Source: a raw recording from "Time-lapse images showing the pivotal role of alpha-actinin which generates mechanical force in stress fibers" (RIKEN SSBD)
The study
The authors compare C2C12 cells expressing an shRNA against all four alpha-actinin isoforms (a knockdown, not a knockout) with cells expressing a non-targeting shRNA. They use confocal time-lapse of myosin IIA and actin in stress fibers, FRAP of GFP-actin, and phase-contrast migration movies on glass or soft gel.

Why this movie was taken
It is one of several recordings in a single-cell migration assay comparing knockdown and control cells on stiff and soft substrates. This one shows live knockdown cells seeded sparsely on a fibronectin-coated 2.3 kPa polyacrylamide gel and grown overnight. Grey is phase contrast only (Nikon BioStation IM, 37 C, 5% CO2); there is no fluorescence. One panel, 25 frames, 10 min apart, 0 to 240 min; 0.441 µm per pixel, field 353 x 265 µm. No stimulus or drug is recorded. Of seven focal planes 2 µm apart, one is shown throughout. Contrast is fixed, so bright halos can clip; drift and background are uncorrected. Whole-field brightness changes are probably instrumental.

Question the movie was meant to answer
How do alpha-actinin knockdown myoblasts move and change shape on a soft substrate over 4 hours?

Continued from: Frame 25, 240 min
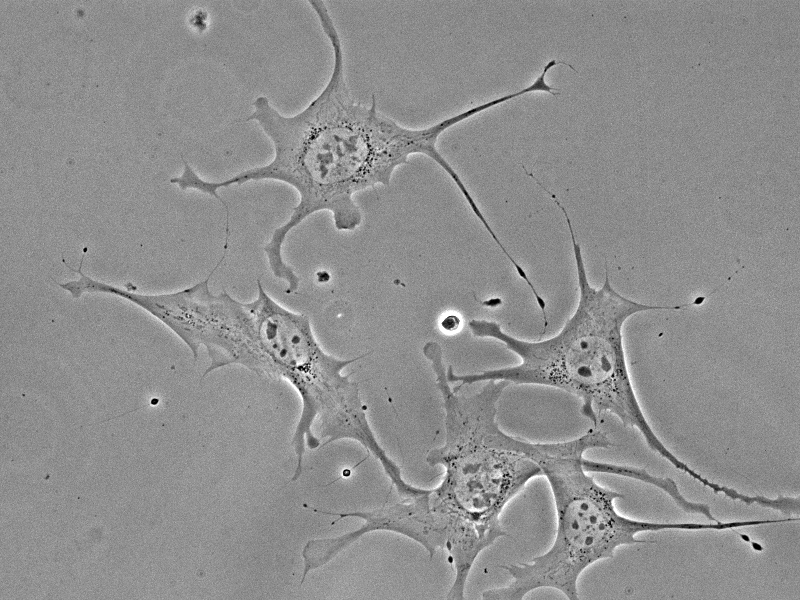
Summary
These alpha-actinin-depleted myoblasts crawl when actin-driven protrusion, adhesion and contraction align, but several arms usually compete. From 0 to 60 min, arms extend, collapse and sometimes reopen within 10–20 min; the left cell's nucleus moves about 19 µm by 30 min and then slips back, and the middle cell's moves about 15 µm in all. Between 60 and 90 min, the cell entering from below forms one broad lamella and its nucleus follows; it turns beside a neighbour's arm by 110–130 min, leaving a rounded piece of its tether over that neighbour, then loses its single front by 150 min. The middle cell travels in a burst after 60 min while its tail stays anchored. By 170 min it sheds that tail, and by 190 min it protrudes from the freed side and reverses. The upper cell moves left in steps, and the lowest full cell mainly reshapes. By 240 min, the crawling cell is moving again and the shed piece has rounded. Myosin probably powers retraction, but no molecule was imaged.

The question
The knockdown cells move in short bursts and change shape continually. Between 0 and 240 min, nuclei end roughly 36 µm (middle), 30 µm (upper), 8 µm (left) and 6 µm (lowest full cell) from their starts, but the small net values hide excursions of about 19 µm (left) and 12 µm (lowest full cell). The 80–130 min frames show polarised crawling, nearly 40 µm in 50 min; 30–60 min shows lengthening arms without lasting travel; 150–190 min shows tail loss and reversal. The cells remain multi-armed, with long, thin tails and reversible collapses. The movie answers the descriptive question partly: five cells, some in contact, in one field. In a control field on the same gel stiffness, from a separate recording, one cell kept a single fingered front and one long tail and its nucleus moved about 50 µm in 2 h before it rounded up and divided; one cell is too few for a comparison. Other work on C2C12 cells found that knockdown blunts the rise of traction with stiffness, and a review proposes that fewer crosslinks destabilise adhesions and speed migration [PMC11347286]. This movie alone cannot show what knockdown or softness causes, and phase contrast shows neither adhesions nor traction.

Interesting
1. The middle cell's shed tail shortens from about 42 µm at 170 min to about 5 µm at 240 min, at a nearly steady 0.5 µm/min. A steady rate fits active contraction by self-sufficient actomyosin better than a decaying elastic recoil. Shortening is clear; the mechanism is moderately likely. Cut tails by laser, image actin, myosin and a membrane-integrity dye, and add blebbistatin.

2. Arms collapse into beaded threads, and some flatten again (60, 130 and 230 min). Beading may reflect membrane tension overcoming weakened cortical or microtubule support, with surviving tip adhesions allowing recovery. Another knockdown field also has beaded threads, whereas tails in two control fields look mostly smooth, though few cells were seen. Reversibility is well supported; the cause is speculative. Score beading blind in many control and knockdown cells, label membrane, actin, tubulin and paxillin, and alter tension osmotically.

3. The left cell's outer bead moves inward by roughly 35 µm from 0 to 210 min, then back outward by about 8 µm by 240 min, after the connecting thread was lost from view. The return slows from about 4 µm in the first 10 min to 1 µm in the last, so its remaining outer tether may recoil elastically. The displacement is clear; recoil is plausible but untested. Cut the inner thread by laser and track the bead at high frame rate.

